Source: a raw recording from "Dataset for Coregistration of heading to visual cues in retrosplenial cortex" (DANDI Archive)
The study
The authors ask how mouse retrosplenial cortex aligns the sense of heading with visual landmarks. Awake head-fixed mice stand in an air-floated circular chamber with visual cues on its wall. A motor turns the chamber and the mouse walks along with the floor, so heading relative to the cues changed while the head stayed still. Local neurons, or axons arriving from the anterodorsal thalamus or higher visual areas, are imaged through a cranial window.

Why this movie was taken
It is one of many recordings in the collection, not chosen for its content. Male mouse SKKS092; identical cues on opposite walls; lighting not recorded. Single-panel two-photon fluorescence of axons and boutons from the anterodorsal thalamic nucleus, virally labelled with GCaMP (6s in the file, 7b in the paper), brighter when an axon is active. Chamber still 0 to 3.8 s, then turning at about 19 degrees/s from 3.9 s to the end at 53.7 s; back at the starting heading at 22.8 and 41.5 s. There are 180 frames, about 0.3 s apart, each averaging 3 raw frames; pixels 1.09 µm, binned 2x2, lightly smoothed, fixed contrast. Motion and bleaching are uncorrected. This is an excerpt of a longer recording; orientation may be rotated or mirrored.

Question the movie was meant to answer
Does fluorescence in these axons and boutons change with chamber movement or heading, and if so where, when, and does it do so similarly on each turn?

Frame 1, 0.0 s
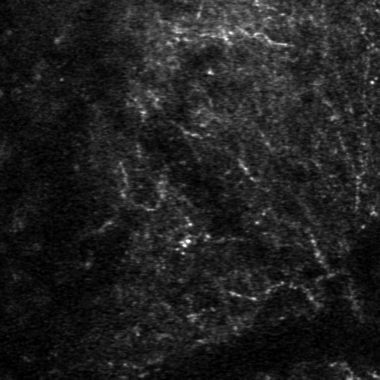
These are the endings of anterodorsal thalamic neurons in the mouse retrosplenial cortex. Thin axons cross the imaging plane as winding threads, and the beads along them are probably boutons, where calcium entry triggers release of glutamate onto cortical cells. Each spike lets calcium in, and GCaMP brightens as it binds that calcium, then fades over roughly a second.

In other work, many anterodorsal cells are head-direction cells, each firing while the animal faces one preferred direction. Turning normally updates that signal through the vestibular system. Here the head is fixed, so vision and walking must do most of the updating. Because the opposite cues match, an axon following heading should peak once per 18.7 s turn, one following the cue view twice, and one following movement or arousal should change when turning starts.

The chamber is still now. A few stretches stand out against dim, grainy neuropil: a tight cluster of bright boutons, a curving beaded axon below it, and a bundle at the far edge of the field. Head-direction cells can fire steadily in a motionless animal, so these may belong to cells tuned to the present heading, but strong expression or sharper focus would look the same in one frame.

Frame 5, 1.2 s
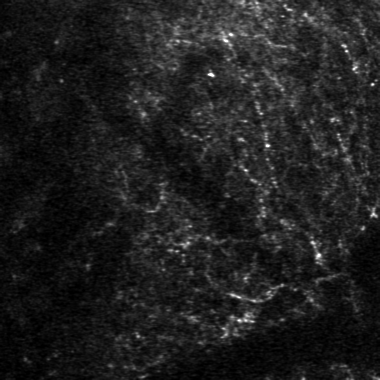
Different stretches of thalamic axon now dominate the plane, although the chamber is still and the heading has not changed. The tight bouton cluster dims gradually, mostly after 0.6 s, and the long axon near the far edge of the dense neuropil fades too. Meanwhile a vertical string of beads and a patch of boutons beneath the curving axon emerge by 0.9 s and persist.

Calcium clearing from some axons while others start firing would fit this pace. However, the curving axon also gains a smoother, more continuous middle stretch, and a faint thread appears near its end. That is what a slight depth shift of the brain would do, bringing neighbouring segments into focus as others leave it, perhaps as the mouse shifts posture. I favour some focus change, with activity possibly mixed in.

The cluster's dimming weakens my earlier suggestion that it reflects steady firing at this heading. Such swaps before turning begins also set a baseline: later changes need to recur at matching headings to count as tuning.

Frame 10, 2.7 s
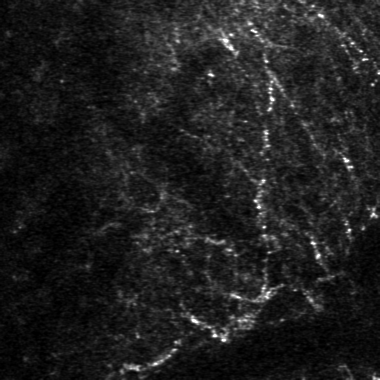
Several thalamic axons probably fire here while the chamber is still and the heading unchanged. Beneath the curving axon, a beaded branch brightens from about 1.5 s, is strong by 2.1 s and stays so. Another stretch farther along the edge of the neuropil follows at 2.4 to 2.7 s. Between those last two frames, a long beaded axon lights up along much of its length, down to the curving axon, together with an oblique thread and beads in the far bundle.

Spikes invading an axon's branches would load its boutons with calcium almost together, as seen here. The curving axon and several isolated bright spots keep their shape, so activity now explains more than the focus change I favoured earlier, though the long axon only partly follows the previous string of beads, so some depth shift remains possible.

Because the axons light up at different times, one shared heading signal seems unlikely. Arousal or small stepping movements might contribute, but chamber rotation cannot.

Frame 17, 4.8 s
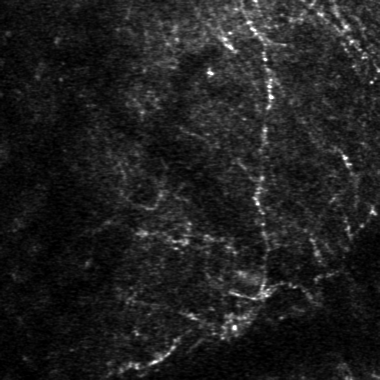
Thalamic boutons probably fire just before turning begins, and the brain itself moves only afterwards. Between 3.3 and 3.6 s, with the chamber still, a knot of boutons beneath the junction of the long and curving axons brightens sharply together with a thin thread leading down to it, and a hazy patch strengthens above the junction. The tissue holds its sideways position to about 0.1 µm over this step, and the neighbouring beaded branch simply continues a decline under way since 2.1 s, as clearing calcium would. Firing therefore explains these gains better than refocusing. The haze could be an active axon lying just outside the plane, although a purely vertical shift cannot be excluded.

Turning starts at 3.9 s without an immediate shared response. A row of beads in the neuropil is brighter by 4.2 s, and the long axon stays bright to 4.5 s. Only between 4.5 and 4.8 s does the tissue jump sideways, by about 2 µm, probably as the mouse braces or begins to walk, and the long axon dims a little over that step. Heading has shifted only about 17 degrees, small against typical head-direction tuning widths, so tuning cannot yet be judged.

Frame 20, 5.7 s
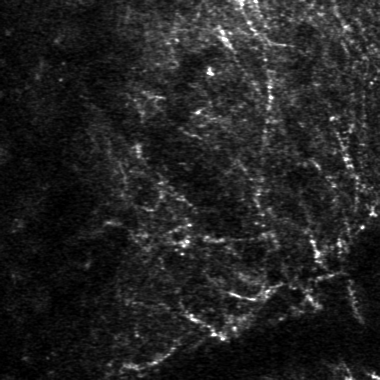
Many thalamic axons probably gain a little calcium together as the mouse starts to walk with the turning floor. Fluorescence of the dense neuropil climbs from 4.5 s to about 17% above its level just before turning, while the dim tissue beyond it does not rise. Arousal or movement-related firing could do this, but the brain had just jumped by about 2 µm, so a denser depth entering the plane may contribute.

Focus is also changing for single axons. The long axon largely loses its lowest stretch between 5.1 and 5.4 s while beads higher up remain bright, faster and less even than GCaMP clearance should be, and over the same steps the far bundle breaks up and new fine threads appear, including a beaded one crossing the dark zone beyond the neuropil edge. Along its upper half, however, the long axon dims gradually, as calcium left by its firing near 2.7 s would.

Firing may also contribute where known segments brighten in place: a short beaded axon near the neuropil edge strengthens through 5.7 s, and the branch beneath the junction lights up again in the last step. Heading is now about 34 degrees from the start; real tuning should bring the same segments back near 24.5 and 43 s.

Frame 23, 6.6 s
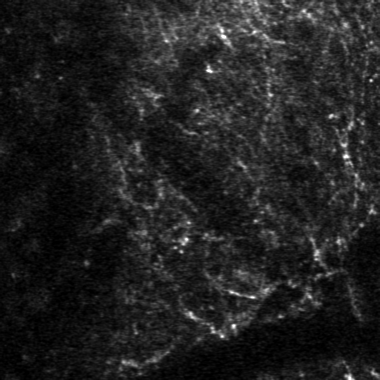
The imaged thalamic arbor probably drifts again in depth and sideways as the mouse walks, with some calcium clearing mixed in. The curving axon keeps its bright middle, but by 6.6 s its limb toward the junction weakens while a faint extension appears at its opposite end. Spiking would tend to brighten or dim both parts together. Bright boutons also shift by about 2 µm in the same direction across the field, most of it in the last step, and a short oblique thread beside the fading long axon sharpens.

Slower fading suits activity better. The long axon's remaining beads dim progressively from 5.7 s, and the short beaded axon near the neuropil edge stays bright through 6.3 s, then dims. GCaMP losing calcium after firing stops could do this, but so could defocus.

The broad rise in neuropil fluorescence persists at about 15% without growing further, so continued turning adds no second surge. Heading is about 51 degrees from the start, so the matching views come near 25.3 and 44 s.

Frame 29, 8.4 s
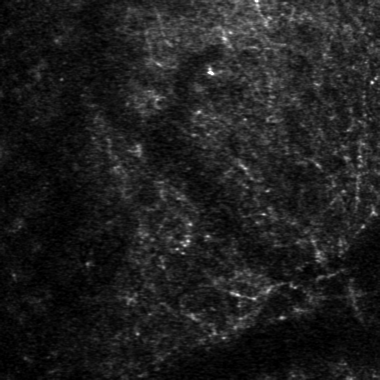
The broad rise in thalamic neuropil fluorescence that followed turn onset is now fading, and individual axons show no common pattern on top of it. The brain probably dipped briefly in depth around 7.5 s as the mouse walked, while several axons also lost signal more lastingly. The curving axon's bright middle weakens from 7.2 to 7.5 s and recovers by 8.1 s, just as a star-shaped patch off to its side appears, peaks near 7.5 s and fades. These opposite, reversible changes suit neighbouring depths swapping through focus better than firing.

Other losses outlast the dip. The beaded axon in the far bundle fades from 6.9 s, and a curved stretch near the edge of the dark zone disappears by 7.5 s. The branch beneath the curving axon ends dimmer too. Calcium clearing after firing stops could explain this gradual fading, but a straight beaded thread sharpens beside the fading bundle axon, so focus has probably not fully returned.

The tight bouton cluster dims modestly as its beads separate more clearly. Heading is now about 86 degrees from the start, matched near 27.1 and 45.8 s.

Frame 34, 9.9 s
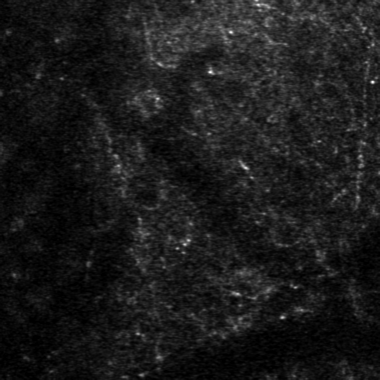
The thalamic arbor probably keeps drifting through focus as the mouse walks, though a few axons may also be changing their firing. The curving axon loses its limb toward the dark zone by 9.3 s, and its middle dims most by 9.9 s, along with the thread crossing that zone. Meanwhile, on the opposite side of the neuropil, a hook-shaped axon fills in around its bend, and the straight beaded axon near the side of the field becomes visible over a longer length. Gaining new stretches suits an axon tilting into the plane better than a spike, which would brighten segments already visible.

The best firing candidate is a beaded axon bordering the dim region: its boutons brighten together at 8.7 s and stay bright. A neighbouring thread appears in the same step, however, so focus could explain both.

The tight bouton cluster and the brightest isolated bouton are dimmer by 9.9 s, which fits either calcium clearing or defocus. Heading is now about 115 degrees, matched near 28.6 and 47.3 s.

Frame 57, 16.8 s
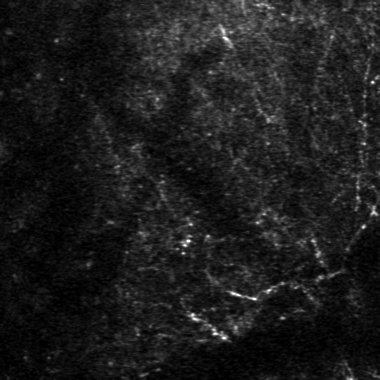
The imaging plane probably swings back through a depth holding the curving thalamic axon and its neighbours, though added firing could help make them so bright. The curving axon stays weak at 11.1 s, sharpens by 13.2 s, fades by 15.6 s and is strongest at 16.8 s. The beaded branch beneath it also dips at 15.6 s, while an axon across the neuropil, near the dim region, is clear at 13.2 and 15.6 s and weak at 14.4 and 16.8 s. This partial alternation favours focus over one shared calcium signal.

By 16.8 s, the curving axon's limb and the stretch joining it to the long axon stand out, recalling the arrangement near the start. Heading is now about 248 degrees, so neither heading nor matching cue view explains that return. The curving axon weakened at the equivalent cue view near 7.5 s; the next heading match is 35.5 s.

The tight bouton cluster is bright again by 11.1 s and stays visible across this wide heading range, arguing against narrow tuning.

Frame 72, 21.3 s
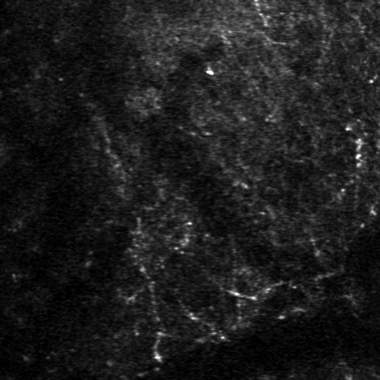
Some thalamic axons probably begin firing late in this first turn, amid further focus drift. Between 20.4 and 21.3 s, a long beaded axon lights up from beside the tight bouton cluster to the neuropil margin, ending in a bright bouton. A thread crossing the curving axon appears by 20.4 s and weakens slightly. The curving axon's middle keeps its shape, so local refocusing alone explains these gains less easily, though tilt could still bring in a whole axon.

The branch beneath the curving axon nearly vanishes at 19.2 and 19.8 s, returns at 20.4 s, then dims. Because the curving axon is bright at 19.8 s, they do not share one signal. Near the side of the field, the straight axon loses its upper stretch while its lower beads strengthen, which suits a depth shift better than spiking.

Heading is about 335 degrees. A heading-tuned axon should light again near 40.0 s, and one following the identical cues also near 30.7 s.

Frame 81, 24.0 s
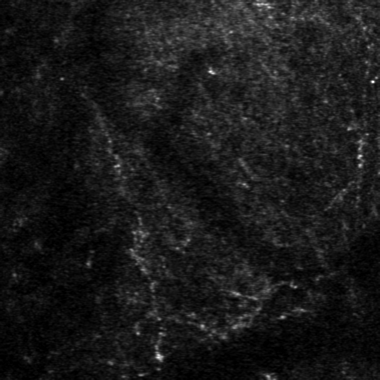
The thalamic axons complete the first turn without the bright pattern of the starting heading returning. At 22.8 s the mouse faces its original direction, yet the tight bouton cluster, prominent at 0 s, is dim: its brightest bead goes by 21.6 s and the rest weaken unevenly. This argues further against narrow, repeatable heading tuning there, although a different depth could hide a recurrence.

The branch beneath the curving axon breaks up by 22.2 s, and a hazy arc of beads grows between the curving axon's limb and the neuropil margin from 22.2 s, while the curving axon's middle gradually dims. Calcium clearance could dim these boutons over such a time, but losses beside a newly emerging arc suit drifting focus.

The long beaded axon behaves more like a firing axon. Its upper beads, lower stretch and terminal bouton all dim together from 21.3 s to a low near 23 s, then brighten together again by 24.0 s. Shared change along one axon, first fading and then renewed, fits calcium clearing before another burst, although a whole axon could also tilt slightly. The matching heading on the next turn falls near 42.7 s.

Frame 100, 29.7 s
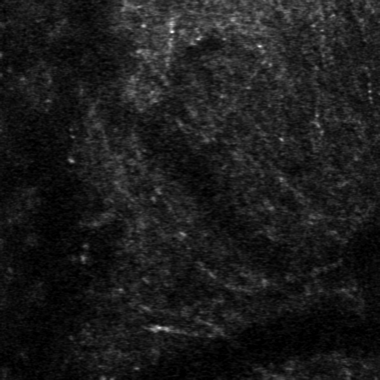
The curving thalamic axon probably fires around 27 s, before the brain shifts depth and hides it. Its middle, faint at 25.8 s, is bright by 27.0 s together with its limb, a side branch and the stretch continuing along the dark zone. Meanwhile, the long beaded axon, which strengthened by 25.8 s, stays sharp down to its terminal bouton. Calcium entering one connected arbor explains this well, although other threads emerge and the straight side axon fades, so tilt may contribute.

The tight bouton cluster brightens modestly by 27.9 s. The long beaded axon has largely faded by 28.8 s while the curving axon stays bright, so they do not share one signal.

By 29.7 s nearly all these structures have vanished or blurred, and a different short axon brightens at the neuropil margin. Such wholesale replacement suits defocus during walking, not silencing.

Heading at 27.0 s was about 81 degrees. The curving axon was visible but not outstanding at the first-turn match, near 8.3 s, so tuning remains unproven; the next cue-view match is 36.4 s, and the heading match 45.7 s.

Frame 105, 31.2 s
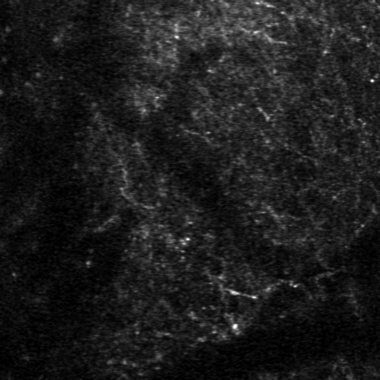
The thalamic arbor probably comes back into focus, which supports defocus rather than silencing as the cause of the loss at 29.7 s. Between 30.0 and 30.3 s, an axon bordering the dark zone, probably the curving one, sharpens from a faint arc into a crisp line with a beaded continuation. Nearby boutons also resolve separately, while the short axon at the neuropil margin fades and is largely lost by 31.2 s. Across the neuropil, a bent thread emerges by 30.6 s, and the tissue shifts slightly sideways, as walking might cause.

The best firing candidate is a bouton at the margin that brightens at 30.9 s and more by 31.2 s, while the neighbouring axon barely changes. A faint thread sharpens above it, so tilt remains possible. This falls near the 30.7 s cue-view match, but the long beaded axon does not clearly relight along its length, giving little support for cue tuning. Heading is about 163 degrees, matched near 49.9 s, with the cue view near 40.6 s.

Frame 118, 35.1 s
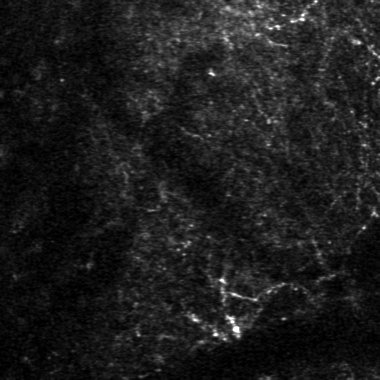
A thalamic axon crossing the end of the curving axon probably fires in bursts here, either side of a brief loss of focus as the mouse walks. It is not the long beaded axon that descended to the neuropil margin earlier, which stays dark: this one has its own upper bead, a shorter shaft and a different bouton, the one that brightened at 30.9 s. By 31.8 s its bead, shaft and bouton are bright together, while the curving axon it crosses barely changes. The branch beneath joins by 32.4 s. At 33.0 s nearly everything smears as the tissue shifts several micrometres, which suits brain motion rather than silencing.

By 33.9 s the curving axon is sharp again, but the crossing axon's shaft stays dark until it relights with its bouton and the branch between 34.5 and 35.1 s. That gap suggests paused firing. However, beaded axons at the far and side edges also brighten around 31.8 and 35.1 s, so a recurring depth or shared arousal remains possible.

Two episodes 64 degrees apart fit no single narrow heading. The 35.1 s cue view returns near 44.5 s.

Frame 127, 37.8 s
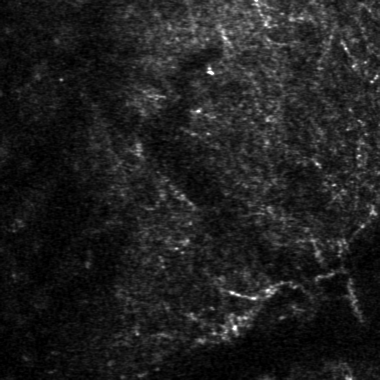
The crossing thalamic axon probably stops firing and clears its calcium here, while a brief change of depth brings neighbouring boutons into view. Its upper bead and shaft are strongest at 35.1 s, about half as bright by 36.6 s and a third by 37.8 s, a smooth decline over one to two seconds that suits GCaMP. As they fade, an arc of beads fills in between the curving axon's limb and the neuropil margin, and the axon's own bouton stays bright among them.

These swaps point to drift as well. Across the neuropil, another beaded axon is briefly continuous at 36.6 s and broken up by 36.9 s, too fast for GCaMP decay, and the surrounding tissue departs most from its usual pattern at the same moment before recovering. A new stretch enters the dark zone by 37.8 s. Depth change may therefore have hastened the crossing axon's loss without being its only cause.

The curving axon is bright at its predicted matches, 35.5 s for heading and 36.4 s for cue view, but equally so before and after, which shows no tuned peak. Heading is about 293 degrees; the cue view returns near 47.2 s.

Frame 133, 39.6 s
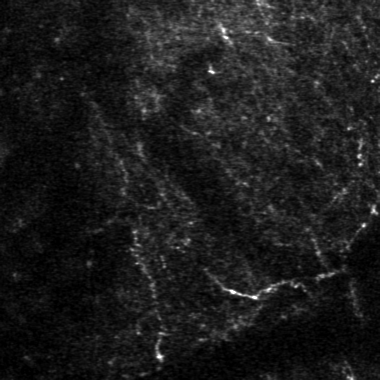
The long beaded axon that descends to the neuropil margin probably fires again here. Its terminal bouton and lowest stretch appear at 39.0 s, most of its shaft follows by 39.3 s, and all stay bright at 39.6 s. Spikes cover such a distance within milliseconds, so the end-first look is not conduction. A frame that catches calcium still rising would show the bouton, with its larger load, before the thin shaft. An axon tilting into focus could look similar, but the surrounding tissue keeps its pattern and the curving axon stays bright, which favours firing.

Drift belongs mainly to the moments before. The arc of beads beside the curving axon's limb had already faded from 37.8 to 38.7 s, reversing the swap seen near 36 s. A few fine threads in the neuropil still emerge around 39 s, so a small tilt is not excluded.

This axon, recognised by the same bouton, lit at 21.3 s at nearly the same heading, about 14 degrees apart on successive turns, so it is the best candidate repeat so far. Its brightness near 25.8 s, at another heading, weakens single-peaked tuning, and mechanical motion locked to chamber position could repeat too. An axon following cue view should return near 48.5 s.

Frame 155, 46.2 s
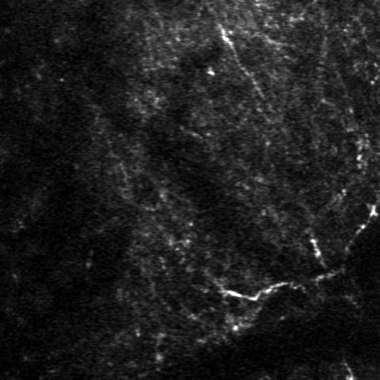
The descending thalamic axon probably fires once more. Its terminal bouton stands out by 42.9 s, its shaft and bouton peak together at 43.5 s, and both then dim until most of the shaft is lost by 45.0 s. A rise within about a second, a slower decline and little change in the surrounding tissue all suit calcium entering and clearing in one axon, better than focus recurring. The peak falls about 40 degrees past the starting heading, within some 20 degrees of its bright spell near 25.8 s one turn earlier. Yet it comes only about four seconds after the axon lit at 39.3 s, so one preferred heading cannot explain both.

Other segments gain as it fades: a bouton beneath the curving axon flares by 45.0 s, and a short branch near the junction strengthens through 46.2 s without changing shape, which suits firing. Across the neuropil, however, a straight axon shows distant beads at 44.1 s, then becomes continuous nearer its bright end as those beads vanish, suggesting tilt.

The curving axon dims at 41.7 s as the field blurs, then is bright at its 45.7 s match but already by 44.1 s. The tight cluster stays faint at the starting heading, further weakening heading tuning there.

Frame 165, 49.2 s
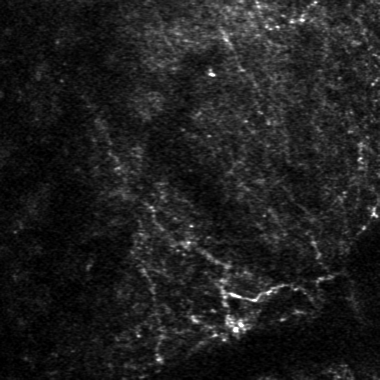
At least two thalamic axons probably fire here in turn, although the imaging plane is shifting too. An axon descending to a bouton at the neuropil margin brightens along its whole length between 47.1 and 47.7 s, then dims through 49.2 s, a pace that suits calcium entry and clearance. An oblique beaded axon follows. Faint at 47.7 s, by 48.3 s it runs down past the end of the curving axon to a knot of boutons, which is brightest at 49.2 s.

The curving axon's middle barely changes beside them, which favours firing. Against this, its limb nearby fades as the oblique axon appears, the side axon weakens, and a new bead row emerges in the far bundle by 49.2 s, all suggesting tilt.

The timing fits the 48.5 s cue-view prediction, if either is the axon lit near 20.4 and 39.3 s. The intervening match, near 29.6 s, was lost to defocus, so cue tuning remains possible but unproven.

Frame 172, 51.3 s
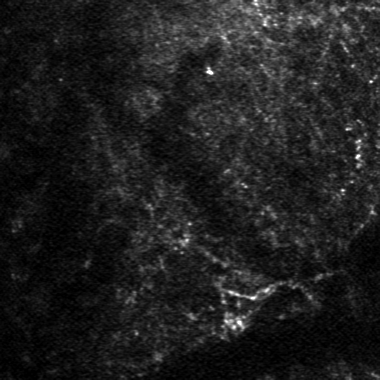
The two thalamic axons that lit in turn probably lose calcium here, while continued depth drift helps hide them. The axon descending to the margin bouton fades smoothly and has largely gone by 50.7 s. The oblique axon loses its upper stretch by 49.8 s but holds its middle until about 51.0 s, and the bouton knot dims only slightly. The descending axon's steady decline suits calcium clearance while the curving axon stays bright. The uneven loss along the oblique axon, and a short branch appearing between the curving axon and the knot by 50.4 s, point to drift. In the far bundle, one bead row gives way to a differently oriented one by the same time.

Near the side of the field, a column of boutons that had faded returns, faint at 51.0 s and bright at 51.3 s. Such a shared rise could be firing, but refocusing would look similar.

Heading is about 189 degrees, matched near 13.9 and 32.6 s. The starting cue view returned near 50.9 s without restoring the initial bright pattern.

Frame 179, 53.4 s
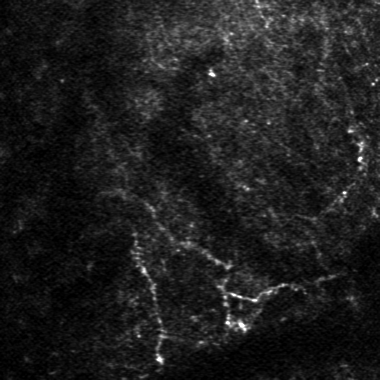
Two thalamic axons probably fire again, together this time, although the brain is also moving. By 52.8 s the axon descending to the margin bouton is lit along almost its whole length, having been essentially absent at 52.2 s. The oblique axon, dimmer until then, strengthens down past the curving axon's end, and its bouton knot rebrightens. The curving axon's middle barely changes, which favours calcium entry. However, its limb fades, the side column gains an arcing continuation and the tissue shifts by about 2 µm, so refocusing could still help bring in both axons.

The descending axon, recognised by its terminal bouton, has now lit near 21.3, 25.8, 39.3, 43.5, 47.7 and 53.1 s. The last four onsets lie 4 to 5 s apart, roughly a quarter turn and more often than a single preferred heading or cue view predicts, while between about 30 and 38 s it stayed dark. Two preferred views, a slow movement or arousal rhythm, or partly recurring focus could explain that. Heading is about 229 degrees. Across these turns, fluorescence changes repeatedly, but uncorrected motion leaves tuning unproven.

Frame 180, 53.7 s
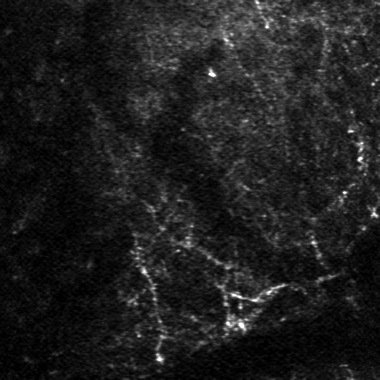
The imaging plane probably slips again across the thalamic arbor as the mouse walks, rather than several axons changing their firing at once. In a single 0.3 s step, the oblique axon's upper stretch breaks up and its middle dims, while its lower boutons and the knot they lead to stay bright. GCaMP rarely loses calcium that fast, and clearance would affect neighbouring stretches more evenly. Meanwhile a beaded segment between the side column and the curving axon brightens, just as the thread feeding into that column's arc fades, and a small branch beneath the curving axon gains beads. This makes focus a likelier cause of the oblique axon's strengthening than I suggested at 53.4 s.

The descending axon and its margin bouton stay lit and the curving axon's middle holds steady, so firing remains possible in the former. Heading is about 235 degrees. The recording ends mid-turn, without a tuned pattern that can be separated from drift.

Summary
Anterodorsal thalamic axons carry heading signals to retrosplenial cortex in other work. Each spike admits calcium into their boutons, where it triggers glutamate release and brightens GCaMP.

While the chamber was still, individual axons and boutons already lit at different times. The largest event was a long beaded axon that brightened along its length between 2.1 and 3.0 s, while the tissue held its sideways position to about 0.1 µm, and faded by 8 s. It never clearly relit, even at the same heading. Turning began at 3.9 s. The brain jumped about 2 µm by 4.8 s, and neuropil fluorescence rose about 17% by 5.7 s, returning to its earlier level near 9.3 s. Later, neighbouring stretches swapped in and out of view as the brain moved with walking, most clearly at 7.5, 29.7 and 33.0 s. The curving axon was bright at many headings. The tight bouton cluster, prominent at 0 s, was dim at 24.0 s, near the same heading.

An axon descending to a bouton at the neuropil margin lit near 21.3, 25.8, 39.3, 43.5, 47.7 and 53.1 s. A separate axon crossing the end of the curving axon lit near 31.8 and 35.1 s, and that stretch lit again with an oblique axon near 48.6 and 53.1 s. The descending axon probably fired, at least from 39 to 48 s: it rose within about a second and faded over the next one to three seconds while the surrounding tissue kept its pattern.

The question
The movie answers this partly. Fluorescence changed before turning (0–3.6 s), so chamber movement is not required. Turn onset was followed by a broad, modest neuropil rise. Rises of 12 to 30% also follow onset in four other recordings of thalamic axons, one from the same mouse. Movement or arousal could cause this, but motion began together with it here, so the cause is not settled. Resolved axons showed no common response.

Heading tuning is not shown: the starting pattern did not return at 22.8 or 41.5 s. The best candidate is the descending axon, which lit at similar headings on successive turns, near 21.3 and 39.3 s and near 25.8 and 43.5 s. It was absent at 6.9 s, the first-turn match for the second pair, and also lit at other headings, so the response was not similar on each turn. Uncorrected motion and only about 2.7 turns prevent separating tuning from focus.

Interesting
1. The descending axon relit every 4–5 s from 39 s, close to a quarter turn (4.7 s), but was dark from about 30 to 38 s. This could reflect several preferred views, a slow arousal or stepping rhythm, or partly recurring focus. My confidence that it fired repeatedly is fairly good, in the rhythm's cause low. Varying turning speed while imaging a calcium-insensitive red label would separate these.

2. Boutons sometimes outlasted or preceded their shafts: the margin bouton and lowest stretch appeared first at 39.0 s, and the oblique axon's knot stayed bright at 51.0 and 53.7 s. Boutons may hold more calcium or clear it more slowly, which I favour at 39.0 s, where the tissue was steady; tilt is equally plausible later. Confidence is low. Fast volumetric imaging during evoked single spikes would test it.

3. One isolated bouton in the neuropil was bright for the first 8 s, fell to about a third or less by 15–19 s, more than doubled within one 0.3 s step at 19.8 s, dimmed again from 24 to 33 s and recovered by 38 s. These swings do not follow heading in a simple way, and could be firing or a small ending crossing the focal plane. I am confident of the changes, unsure why. A red structural label imaged alongside GCaMP would distinguish these.

